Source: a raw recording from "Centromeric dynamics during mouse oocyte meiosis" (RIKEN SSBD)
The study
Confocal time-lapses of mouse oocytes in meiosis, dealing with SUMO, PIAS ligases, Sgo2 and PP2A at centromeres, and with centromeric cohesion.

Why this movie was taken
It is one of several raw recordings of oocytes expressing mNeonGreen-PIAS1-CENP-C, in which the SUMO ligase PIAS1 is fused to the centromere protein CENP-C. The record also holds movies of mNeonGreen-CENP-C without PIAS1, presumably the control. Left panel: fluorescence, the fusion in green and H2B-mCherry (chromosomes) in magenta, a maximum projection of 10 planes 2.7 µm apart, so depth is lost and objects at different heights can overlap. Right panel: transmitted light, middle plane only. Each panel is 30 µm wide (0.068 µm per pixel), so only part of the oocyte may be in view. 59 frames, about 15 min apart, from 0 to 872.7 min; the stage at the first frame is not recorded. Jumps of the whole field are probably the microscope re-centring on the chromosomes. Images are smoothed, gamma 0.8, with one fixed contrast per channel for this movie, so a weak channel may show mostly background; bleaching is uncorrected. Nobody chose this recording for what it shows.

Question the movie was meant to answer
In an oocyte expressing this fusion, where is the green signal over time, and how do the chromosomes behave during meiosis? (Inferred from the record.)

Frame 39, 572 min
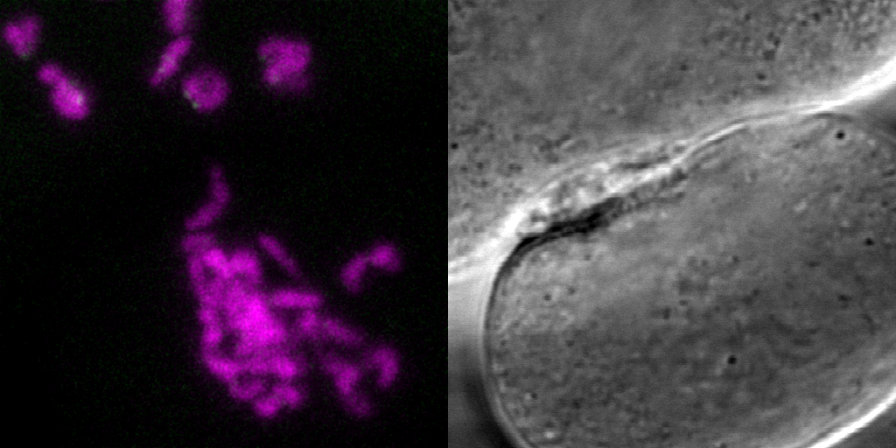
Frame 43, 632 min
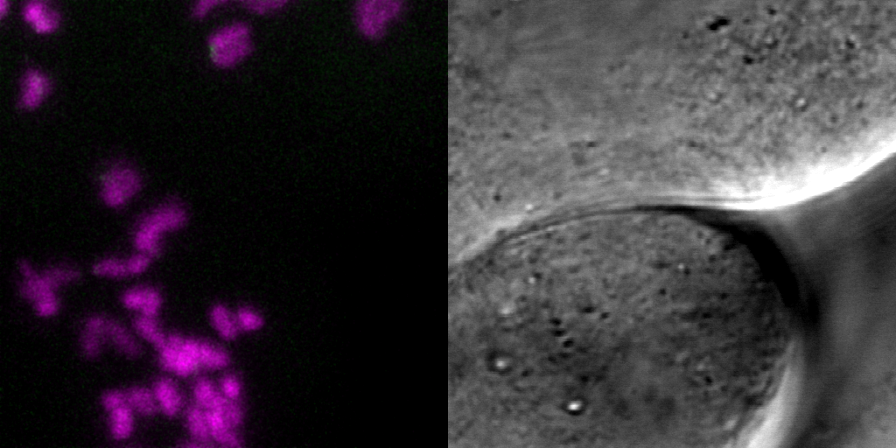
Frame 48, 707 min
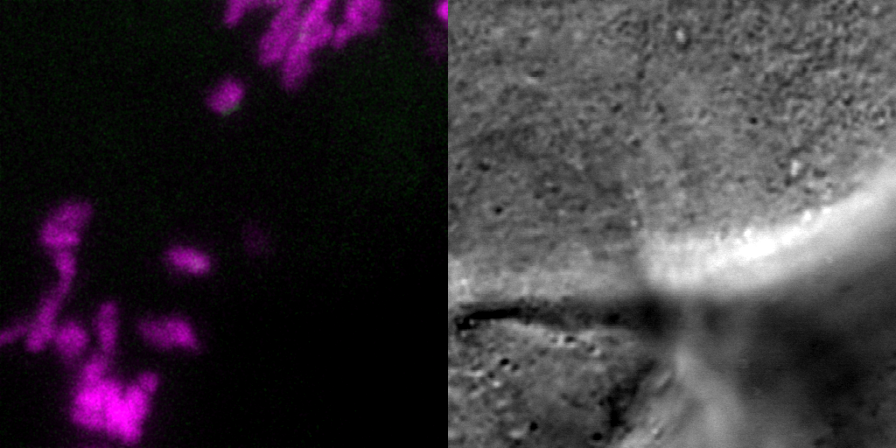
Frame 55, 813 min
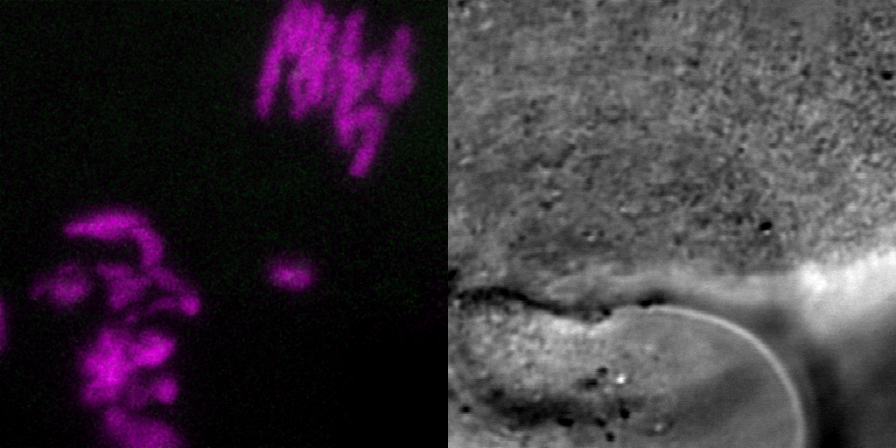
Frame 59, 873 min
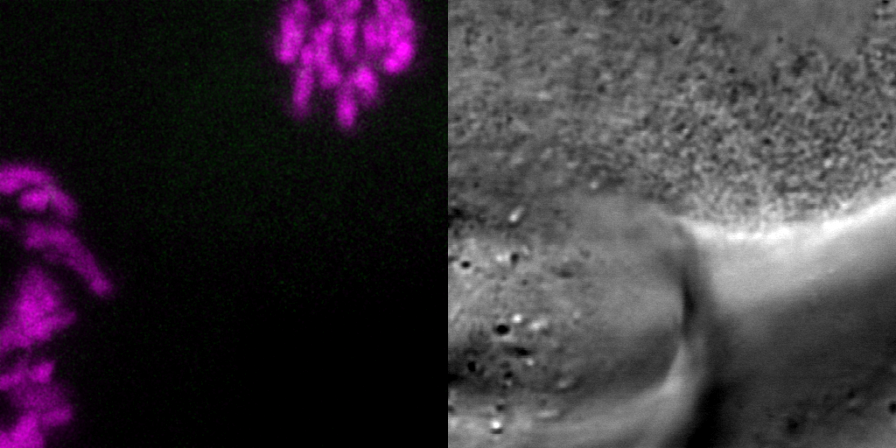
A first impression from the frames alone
Late chromosomes form parallel rods, partly end to end in rows, staggered along the presumed spindle axis. Seen: from 707 min the oocyte's chromosomes share one axis. At 767-843 min they are slim parallel rods at staggered positions. At 843 min several rows look like two or more bodies in series with narrow gaps, and at 873 min they are shorter and lobed. Established: telocentric sisters in meiosis II normally stay joined at the pericentromere with their arms free, so a compact plate is expected. Inference, in two opposite directions. (a) Centromeric cohesion is lost, and single chromatids are each oriented by one kinetochore. (b) Sister arms or their tips are still joined, by residual cohesin or DNA tangles, so sister pairs are drawn out like small bivalents. Rows in series fit (b) somewhat better, but overlap of staggered single chromatids would look the same. My summary noted similar rods in a second fusion oocyte and stubbier control chromosomes, so this deserves a direct comparison.

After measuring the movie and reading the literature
Rod-like late egg chromosomes, cause not resolved
Late in this movie the mouse egg's chromosomes line up as slim parallel rods, seen clearly in two of four oocytes carrying the fusion and in neither of two controls, but whether the rods are opened sister pairs or separated single sisters could not be decided.

The test that would say what L4's rods are came out uninformative. Of 12 late bodies with a usable green spot, 5 had it in the middle third and 2 in the end third, close to chance. What follows separates what is seen from what is carried over from another oocyte.

Seen: after a disordered first division, the oocyte-side chromosomes of L4 are slim rods sharing one axis in frames 52-59. Rows at 843 min are 3.0-6.7 um long with two to four H2B maxima and shallow to moderate dips. Late orientation coherence is 0.28-0.45 in L4 and 0.22-0.33 in fusion oocyte L7, against at most 0.15 in two controls; the ranking survives heavier smoothing and matched noise. Rods are clear in two of four fusion oocytes and neither control.

Several measurements do not support a clean difference. Earlier in meiosis II control L8 reaches 0.27; array extent, chord length, watershed aspect ratio and axis order overlap. Projection and tilt can hide rods in one oocyte and show them in another, and staggered bodies overlapping in depth can make false rows. The field edge cuts the L4 set. Parallel alignment itself is not a product of noise or averaging, but rows in series may partly come from projection.

The first reader offered lost cohesion or residual arm joining. A third reading is opened sister pairs held near the centromere. In L7 frame 35, 8 of 8 usable bodies carry green in the middle, against 16 of 54 in four control frames; meiosis I bodies give 4 of 30 middle and 19 at the end, so the test can see end centromeres. That is one frame of one oocyte; frames 36-37 gave 7 of 11, mostly the same chromosomes. L24 gave 12 of 23. Late L7 bodies resemble controls.

Normal prometaphase II chromosomes turn parallel to the spindle axis and wobble about the equator, with congression taking about 70 min (PMC6680117). L4's array stays loose for over 160 min. Delay, its damaged division, or the fusion could each be the reason; none was tested.

I give opened pairs about 50%, single chromatids 25%, other content after the bad division 15%, and arm-joined pairs 10%. Stage, spindle axis and the identity of L4's rods are inferred. The probable source, Ding et al. 2018, could not be read. Centromere-stained spreads, full stacks and ligase-dead fusion oocytes would settle it.

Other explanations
(a) Centromeric cohesion lost, single chromatids each oriented by one kinetochore: about 25%. For: loose array, many short bodies. Against: only the pairs in another oocyte (L7). Untested in L4: no reliable count, no spread. (b) Sister arms or tips joined, drawn out like small bivalents: about 10%. It predicts green at the outer ends of two-body rows. L4 spots are not enriched at ends (9% vs 8% random within 0.35 um, 42% vs 5% for meiosis I; 2 of 12), but compact control plates also give only 8-13%, so crowding weakens this. (c) Other content after the disordered first division, such as missegregated whole bivalents: about 15%. For: lagging chromosomes at 497-542 min and a scattered set afterwards. View and timing alone could produce the difference between oocytes under any of these; chance overlap of staggered bodies probably explains rows with 3-4 peaks.

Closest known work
Nearest: PMC6680117 (opened, passages), live CENP-C/H2B tracking in normal mouse oocytes; prometaphase II chromosomes become parallel to the spindle axis and wobble perpendicular to the equator, inter-centromere distance rises to 1.6 um. Same: parallel, staggered chromosomes. Left as new: slim rods in rows and an array loose for over 160 min in a PIAS1-CENP-C oocyte. PMC12436617 (opened, passages) cites Ding 2018 for PIAS/SUMO in keeping pericentromeric cohesion after anaphase I, and reports single chromatids on loss of separase inhibition; no PIAS1-CENP-C. PMC8629431 (opened, passages): dyads held by pericentromeric cohesin biorient in meiosis II. PMC11291024 (opened, passages): telocentric sisters normally form a V held at the centromere end, as in L7 frame 35; distal cohesion in Peromyscus is the analogue of rival (b). PMC10172491 (opened, passages): nothing on this shape.

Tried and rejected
Row profiles to place the centromere in the gap: inconsistent. Chromatid count by watershed: unreliable, 46 bodies at anaphase I, 18-20 in L4 late, 13-26 in controls. Green spot spacing: L4 1.15 um, L7 0.80-0.87 um, controls 0.89-1.17 um, no group difference. Axial H2B dip under green spots: 1.16, equal to random. Watershed axis order: L4 0.39-0.50, control L8 0.40-0.49, no difference. Median green offset in segmented bodies: L4 0.41, controls 0.46-0.54, overlapping. Spindle in transmitted light: not resolved. Not possible here: tubulin, spreads, z-stacks, ligase-dead fusion.

